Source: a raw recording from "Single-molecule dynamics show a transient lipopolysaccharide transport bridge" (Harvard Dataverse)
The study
The authors label one subunit at a time (LptA, B, C, D or E) of the machine that carries LPS from the inner to the outer membrane, and film single molecules in bacteria (live Escherichia coli, inferred). Other recordings in the collection involve arabinose induction of LptC variants or LpxC inhibition.

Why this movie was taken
It is one of several untreated LptB recordings made for tracking. LptB is the cytoplasmic ATPase of the inner-membrane complex. Yellow to white: labelled LptB (tag and dye unknown; '6nm' in the file name is not explained). Blue: cell bodies from one inverted phase-contrast still taken about 39 s earlier and repeated in every frame, so it cannot show change and may be offset. TIRF lights only the side of cells next to the coverslip. 150 frames, 0.10 s apart, 0 to 15.2 s, from the start of a 61 s recording; no stimulus. Crop 30.7 µm wide, 0.080 µm per pixel, smoothed, background subtracted, fixed contrast, no bleach or drift correction. Spots can vanish by bleaching, blinking or leaving the lit zone; some may be dye on the glass. Brightness and spot counts cannot be compared between movies.

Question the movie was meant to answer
Where do labelled LptB spots appear, and how do they behave over time in untreated cells?

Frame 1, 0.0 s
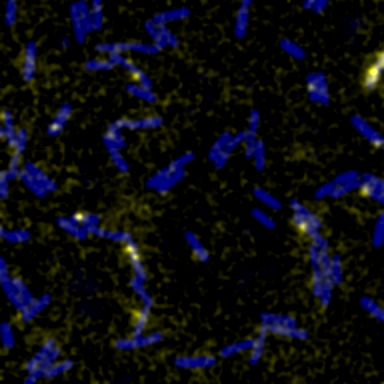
LptB is the cytoplasmic engine of the LPS export machine. From other work, an LptB dimer binds the membrane proteins LptF and LptG, which associate with LptC. ATP binding and hydrolysis by LptB drive LPS extraction from the inner membrane and its movement onto a periplasmic bridge of LptC, LptA and LptD's periplasmic domain; LptD and LptE then insert it into the outer membrane (PMC8727689). Labelled LptB therefore reports on the engine, and its motion should hint at its partners: a complex tethered through a bridge should move little, an unbridged inner-membrane complex should wander in the membrane, and free cytoplasmic LptB would probably blur within one 0.1 s frame.

At the start, a minority of the rod-shaped cells carry distinct LptB spots, among them one near a pole of a lone cell and two close together along a cell in a chain. Compact spots suggest molecules slow enough to stay focused, probably membrane-associated, though molecule number and bridging remain unknown. Many cells show only faint signal or none, which does not mean they lack LptB, because only the coverslip-facing side is lit and unlabelled or bleached copies are invisible. The intense elongated signal at the field edge lies over a cell body cut off by that edge, so this one cell is far brighter than its neighbours, through many labelled copies or perhaps damage and dye uptake. Mobility needs later frames.

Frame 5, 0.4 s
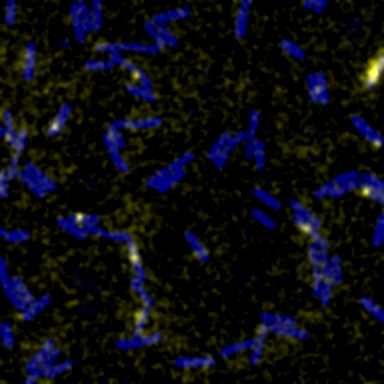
LptB spots already differ in mobility. In the chain cell, the two neighbouring spots, about 0.8 µm apart at first, merge into one intense patch within 0.1 s, then form an elongated and briefly double signal before dimming. At least one molecule probably shifted several tenths of a micrometre along the cell, as an inner-membrane complex without a bridge could do. Overlap below the resolution limit explains the merging without any binding between complexes, and blinking or axial movement could explain part of the change.

By contrast, the compact spot at the edge of the small cluster and the one near the lone cell's pole stay almost in place. LptB held there by a transenvelope bridge would behave this way, but so would slow unbridged complexes or, especially for the edge spot, dye on the glass. Four-tenths of a second is too short to separate these or to show whether a molecule switches between mobile and confined states.

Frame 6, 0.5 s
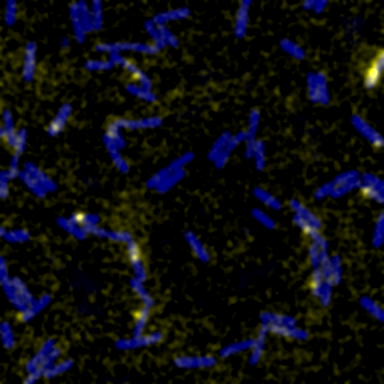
Most LptB spots held their positions over this 0.1 s step, including those at the small cluster's edge and near the lone cell's pole, while the chain cell kept its elongated signal. That persistence fits slow, probably membrane-associated LptB, but does not prove bridging. With a diffusion coefficient of about 0.01-0.1 µm²/s, plausible for a membrane complex in *E. coli*, even an unbridged complex would move only about 0.06-0.2 µm per frame, hard to see by eye. Confinement shows only over many frames.

A spot appears at the side of the large cluster and another sharpens in the lower chain, while the edge spot brightens. Molecules moving into the lit zone, slowing or blinking on could explain these, but one frame cannot separate them from flicker.

The earlier jump of several tenths of a micrometre in 0.1 s would be fast for an unbridged complex, so blinking or a second molecule deserves more weight there than I gave it.

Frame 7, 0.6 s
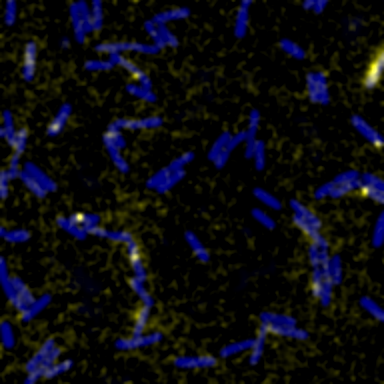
The longer-lived LptB spots remain confined to within what can be resolved over one more frame. The molecules at the small cluster's edge, near the lone cell's pole and in the upper chain keep their places, and the chain cell's elongated signal is now more compact. For the edge and polar spots this extends the stillness to 0.6 s, which favours slow or tethered LptB over a freely diffusing protein. It still cannot separate a bridged complex from a slow unbridged one, or exclude dye on the glass at the cluster's edge.

The spots I noted last time at the side of the large cluster and in the lower chain have dimmed but are both still visible, the second at a site that has been lit since 0.0 s. Dimming over one step is no sign of departure, so both are probably real emitters, LptB or, for the one beside the lower chain, perhaps dye on the glass. Faint, broader signal strengthens in a lone cell near the upper-left edge. LptB moving fast enough to blur during the exposure could produce this, as could out-of-focus molecules or cell autofluorescence.

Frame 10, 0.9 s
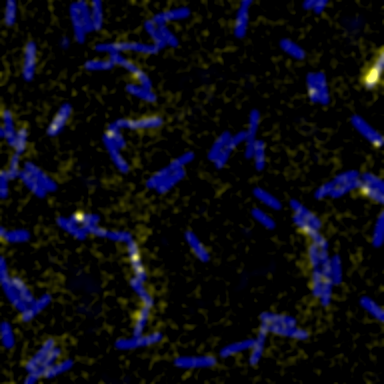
In the chain cell, one LptB spot stays put while a second appears beside it. The main spot holds its place within about 0.1 µm throughout. At 0.8 s another signal appears roughly 1.1 µm further along the cell, and at 0.9 s it is a distinct, compact spot. The main spot never left, so the newcomer is most simply a second molecule that slowed, entered the lit zone or blinked on. This supports the two-molecule reading of the early merging and weakens my first idea of one LptB jumping along the cell.

The spots at the small cluster's edge and near the lone cell's pole remain fixed to 0.9 s, consistent with bridged complexes but not yet distinguishing them from slow unbridged ones, or from dye on the glass at the edge. A faint LptB spot persists from 0.7 s in the upper-right cell pair. The broad signal in the upper-left lone cell has faded, so I would no longer read mobile LptB into it.

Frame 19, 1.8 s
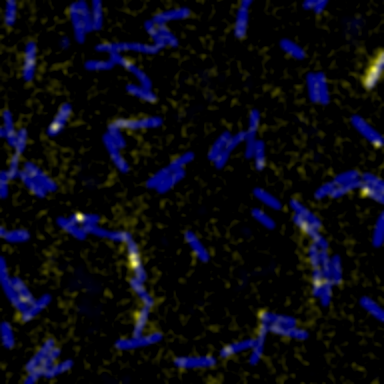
LptB in the chain cell now reads as two molecules with different fates. The original spot keeps its place to 1.0 s and is dark by 1.1 s. The newcomer remains and moves back about 0.5 µm toward it by 1.6 s, passing through intermediate positions as a mobile inner-membrane complex would. At 1.7-1.8 s a second signal lights beside it, close to the original site, perhaps the first molecule blinking back on. A complex slowing next to a blinking neighbour explains this, but identity is lost whenever the two dim or overlap.

Beside the large cluster, LptB wanders within about 0.6 µm of the cell's flank from 1.0 to 1.8 s, changing place almost every frame. Diffusion near 0.1 µm²/s would do this, more than a rigid tether should allow.

LptB at the small cluster's edge and near the lone cell's pole stays fixed to 1.8 s, strengthening the case for tethering or, at the edge, dye on glass. The lower-chain spot persists at one site just beside the cell, so dye on the glass is a real possibility there too. The faint spot in the upper-right pair has vanished, by bleaching, blinking or departure.

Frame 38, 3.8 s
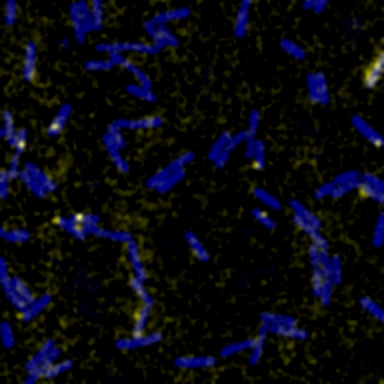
LptB passes from moving to held in the left-hand cluster. A spot lit there from about 2.2 s moves about 0.5 µm between 2.6 and 3.1 s, then keeps its new place within about 0.2 µm to 3.8 s. An inner-membrane complex captured by a bridge or another partner could look like this, but a slow complex that merely pauses, or a second molecule lighting nearby, could too.

In the chain cell, after the double signal, one compact spot holds its place within about 0.2 µm from 2.1 to 3.5 s, then is gone at 3.8 s. A membrane complex diffusing at 0.1 µm²/s would typically cover about 0.7 µm in that time, so this molecule was slower or held. At 0.01 µm²/s the expected 0.2 µm would look the same. Its abrupt loss could be bleaching, blinking or release into fast motion.

At the tip of the lower-right cluster, LptB dwells at one site from the end of the last stretch and is gone by 3.5 s. The small-cluster edge and polar spots remain fixed to 3.8 s. A weaker second spot, about 0.8 µm from the edge spot, emerges at 3.5 s and persists, perhaps another molecule slowing or blinking on.

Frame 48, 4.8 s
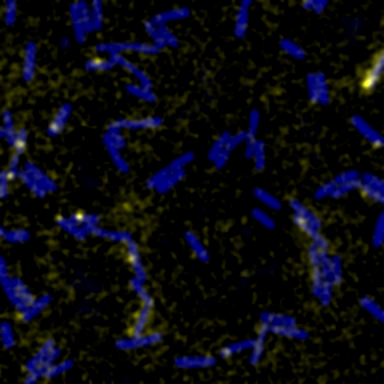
Several LptB molecules now show confined dwells of under a second, and some sites go dark and light up again. In the upper part of the long chain, a spot is present at 4.1-4.3 s, missing at 4.5-4.6 s and back at 4.8 s within about 0.4 µm. A dye that blinks on a nearly immobile complex explains this most simply, though one molecule leaving and another arriving would look the same. So spot loss should not be read as release from a bridge without other evidence.

Near a pole in the lower cluster, LptB appears by 4.1 s and stays put to 4.8 s, as a slow or tethered complex would. At the foot of the chain, another brightens at 4.0-4.1 s, then fades while its centre shifts by up to 0.5 µm, perhaps slow wandering in the membrane.

The small-cluster edge spot and the polar spot remain fixed to 4.8 s. The edge spot's companion, which I called persistent, is gone by 4.5 s.

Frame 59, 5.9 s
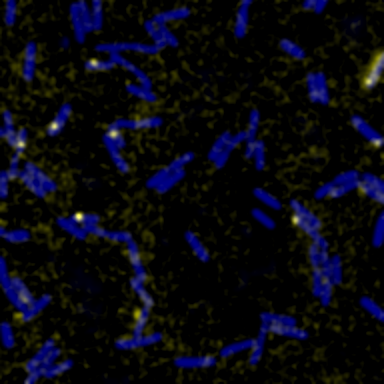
An LptB molecule settles at the bend of the V-shaped cluster. A spot there at 5.1-5.2 s dims and shifts, then becomes compact and bright by 5.7 s, staying within about 0.5 µm. A membrane complex slowing as it gains partners could look like this, but so could a blinking dye on a complex already in place.

LptB in the short cell of the upper chain stays visible while its centre moves back and forth by up to about 0.5 µm, never travelling the full cell length. That suggests slow wandering within a limited stretch of membrane, more than a rigid tether would allow, though a second molecule could mimic the larger shifts.

Other dwells end with little sign of prior drift: the spot near a pole in the lower cluster is gone by 5.0 s and the lower one at the left edge by 5.9 s. Bleaching, blinking or release all fit. The small-cluster edge and polar spots stay fixed to 5.9 s, with no lasting change in brightness.

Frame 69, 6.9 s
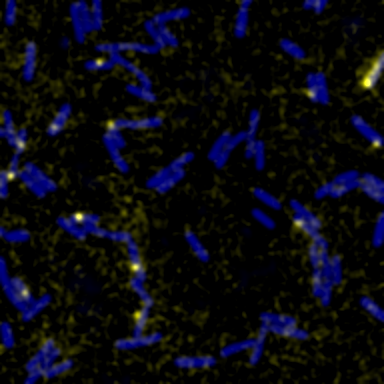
An LptB molecule in the upper part of the long chain gives the clearest run of movement so far. Distinct from 6.0 s, it barely moves to 6.2 s, then advances step by step down the chain, covering about 0.9 µm by 6.9 s while staying compact. The edge and lower-chain spots keep their places, so the field is not drifting. Diffusion at roughly 0.1-0.3 µm²/s could produce this run, suggesting an unbridged inner-membrane complex. Its steady direction needs no motor, since a short random walk can look directed. One track cannot fix the rate, and a replacement molecule is less likely.

I called the LptB at the V-shaped cluster's bend settled, but that was premature: it is dark at 6.0-6.1 s, and signal returns by 6.3 s about 0.6 µm away, then holds at the bend's outer corner, as a moved or different molecule. At the left edge, LptB relights by 6.6 s within about 0.05 µm of the spot lost by 5.9 s and stays put, which favours a blinking dye on one immobile complex over exchange. The polar spot keeps its site and its brightness, so mobile and confined molecules coexist.

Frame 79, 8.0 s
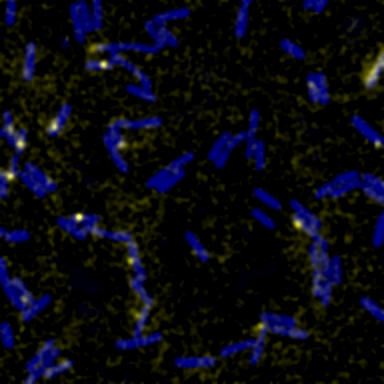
The LptB molecule that moved down the long chain pauses at 7.1 s and is lost by 7.4 s. A spot at 8.0 s lies about 0.7 µm back up the chain. It could be the same complex after reversing, which would fit undirected diffusion, or another molecule, so the gap breaks the track.

LptB in the upper chain's short cell shifts about 0.3 µm by 7.1 s, then slows and stays within about 0.1 µm from 7.7 to 8.0 s. An inner-membrane complex capturing a partner or bridge could do this, but chance pauses do too.

At the bend of the V-shaped cluster, LptB holds until 7.2 s and is gone by 7.4 s; the 8.0 s spot, about 1.8 µm away, is probably a different molecule. LptB beside the large cluster dims and brightens at one site, favouring blinking over exchange. Another site, at the lower-right cluster's junction, is occupied from 7.1 to 8.0 s. The small-cluster edge and polar spots remain fixed.

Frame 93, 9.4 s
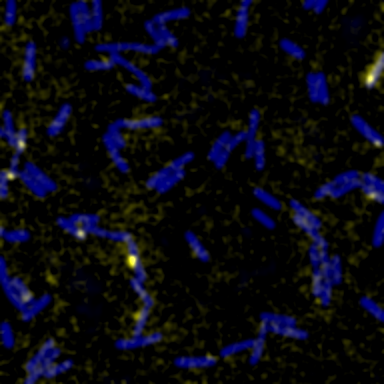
Two LptB molecules that had kept their places from the start go dark within half a second of each other. The one near the pole of the left-hand lone cell holds its site to 8.5 s and falls to the cell's background within one frame. The one at the small cluster's edge holds to 8.8 s, dims at 8.9 s and is gone at 9.0 s. Single-step loss without drift fits bleaching or blinking of one dye on a nearly immobile complex, and argues against a large aggregate; release remains possible, and neither excludes dye on the glass at the edge. The spot across the small cluster at 9.4 s is not the edge molecule relocated, because both sites were lit together at 8.2 s. The polar spot in the right-hand lone cell stays.

In the upper long chain, two LptB spots 0.8-1.0 µm apart are both visible by 8.5 s. Both travel about 0.5 µm up the chain, still separate at 9.1 s, then overlap in one brighter spot near the first site by 9.2-9.4 s. Two mobile complexes meeting below the resolution limit explain this without binding, and their coexistence further weakens my idea that one molecule reversed here.

In the lower arm of the V-shaped cluster, LptB stays within about 0.3 µm until 8.9 s, then is lost. The upper chain's slowed molecule also fades in place, so its dwell outlasts a brief pause, but bridging remains unproven.

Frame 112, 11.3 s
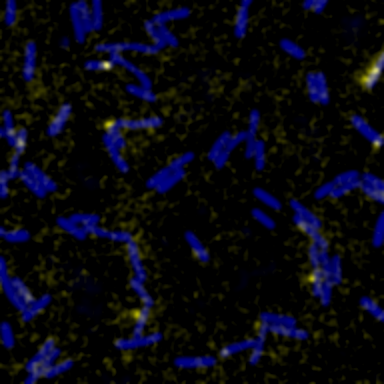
Most LptB stays confined here, but one molecule at the small cluster is caught moving. A spot on a cell's flank keeps within about 0.2 µm from 9.9 to 10.4 s, then slides about 0.8 µm along the cell by 10.6 s, dimming as it goes, and is lost by 10.8 s. An intermediate position at 10.5 s makes one travelling complex likelier than two molecules blinking in turn, though it ends where a spot stood at 9.4 s, so a handover is possible. An inner-membrane complex leaving a partner, or simply diffusing after a pause, could do this. The old edge site stays dark, as expected after bleaching.

In the upper long chain, a spot stays within about 0.5 µm from 9.4 to 11.0 s despite nearly vanishing at 10.0 s, then is gone at 11.3 s. A complex as mobile as the earlier runner would typically cover 0.6 µm or more in that time, so this one is somewhat slower. LptB in the upper chain's short cell is dark from 9.4 to 9.8 s and relights about 0.4 µm from its last dwell, then holds; a blinking dye on a slow, slightly mobile complex, or a second molecule, would fit.

LptB beside the large cluster shifts about 0.4 µm and then holds one site from 10.7 to 11.3 s, and the right-hand polar spot remains fixed.

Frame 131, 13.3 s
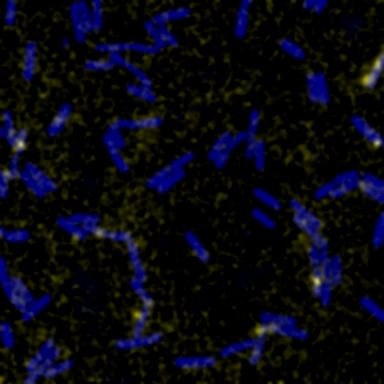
LptB confinement lasts for seconds at several sites, and some dwells now end or shift. In the upper chain's short cell, one spot keeps its place within about 0.2 µm from 11.3 to 12.7 s, lies about 0.4 µm away by 12.9 s and is missing at 13.3 s. A slow or bridged complex would dwell like this, but the shift could be a freed molecule or a second one, and the loss could be bleaching, blinking or release.

Beside the large cluster, LptB keeps its site to 12.9 s, then moves about 0.35 µm inward, nearer the cell's midline, by 13.3 s without going dark. Its unbroken light, dimmer only briefly at 13.0 s, speaks against in-place blinking. A tethered complex freed and caught again could do this, as could a complex wandering slowly over a few tenths of a micrometre.

In the long chain, LptB present at 12.2-12.6 s shifts about 0.6 µm. The spot lit at 13.3 s, over 3 µm away, is probably another molecule. At the lower-right cluster's junction, LptB is seen again near its earlier site. The right-hand polar spot remains fixed.

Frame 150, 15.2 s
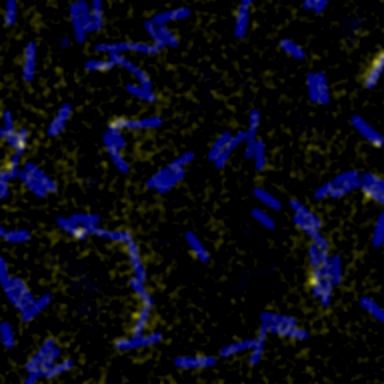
LptB ends this stretch largely confined, with some sites relighting. In the upper chain's short cell, LptB is back near its earlier site by 14.1 s and stays within about 0.2 µm to 14.9 s, then dims. At the long chain's head, a spot nearly disappears at 14.9 s and returns by 15.2 s within 0.3 µm. Both favour blinking on slow complexes over release and recapture.

Beside the large cluster, LptB shifts about 0.3 µm back outward while staying lit. Slow wandering over a few tenths of a micrometre explains its moves more simply than release and recapture. At the long chain's bend, LptB brightens by 13.9 s, shifts about 0.4 µm by 14.6 s and is gone by 15.2 s, so slight mobility persists.

The right-hand polar spot has stayed fixed for 15 s, scattering only about 0.03 µm around its site and never going dark. Even at 0.01 µm²/s, free diffusion would typically cover nearly 0.8 µm, so if this is one molecule it is probably held, as a bridged complex would be. Polar trapping or an aggregate remains possible. LptB in the left-hand cluster has been held almost as tightly since about 3 s. The spot just beside the lower chain has been as persistent, yet it may be dye on the glass, so stillness alone does not prove bridging.

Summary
LptB is the cytoplasmic ATPase that drives LPS out of the inner membrane through LptFG and onto a periplasmic bridge (known from other work). Here, LptB showed both confined and mobile behaviour in untreated cells. From 0.0 s, compact spots occupied a minority of cells. Many stayed within about 0.3 µm for under a second to several seconds, then went dark, and some sites relit. A few were essentially immobile: the spot near the pole of the lone cell at the right kept its place to about 0.03 µm for all 15.2 s. Movement recurred: one spot in the long chain advanced about 0.9 µm between 6.1 and 6.9 s, two travelled up the same chain about 0.5 µm from 8.5 to 9.1 s, and one slid about 0.8 µm along a cell of the small cluster at 10.4-10.6 s, probably as unbridged membrane complexes. In the left-hand cluster, one spot moved about 0.5 µm at 2.6-3.1 s and then stayed at its new site to the end, the best candidate for capture. No event showed a bridge itself forming or breaking.

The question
The movie answers this partly. Labelled LptB appears as sparse spots in isolated cells, chains and clusters, both along cell sides and near poles. Confined and mobile spots coexist. The right-hand polar spot shows confinement throughout; the clearest movement is from 6.1 to 6.9 s, at roughly 0.1 µm²/s, slower than a simple single-helix protein in this membrane (about 0.4 µm²/s, PMC4276291). The chain spots at 0.0-1.8 s are at least two molecules that overlap or blink. Confinement is consistent with bridging but does not demonstrate it: another inner-membrane protein, TonB, is confined to a region of about 0.27 µm radius (PMC5147803), and aggregates remain possible. Dye on glass is a real alternative for sites such as the one beside the lower chain, since another untreated LptB recording has a long-lasting spot nearly 2 µm from any cell. Dwell times and the mobile fraction need tracking with bleaching controls, and fast cytoplasmic LptB would probably be missed.

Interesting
1. Some sites light repeatedly. At the left edge, LptB is lit at 4.8-5.7 s, goes dark, and is lit again at 6.6-10.2 s within about 0.05 µm of the same place. This could be one blinking complex or a preferred assembly site; I favour blinking, with moderate confidence. Test by varying laser power, comparing fixed cells, and co-imaging LptD in a second colour.

2. Polar LptB differs between cells. The right-hand polar spot persists, while one in the lone cell at the left stays just as still until it goes dark in a single step at 8.6 s. That step fits one dye on a held complex; the right-hand spot could be the same or an aggregate, and two cells prove little. Test with pole mapping across many cells, bleaching-step counts, and LptA depletion: loss of Lpt components makes the bridge come apart (PMC8727689), which should free bridged complexes but not aggregates.

3. The edge cell is far brighter than its neighbours. Its signal falls by more than half over 15 s while separate compact spots appear and shift within it, as many LptB copies bleaching would do. Damage and dye uptake remain possible; I lean towards many copies, with low confidence. Test with unlabelled controls, a viability stain and immunoblotting for average expression.

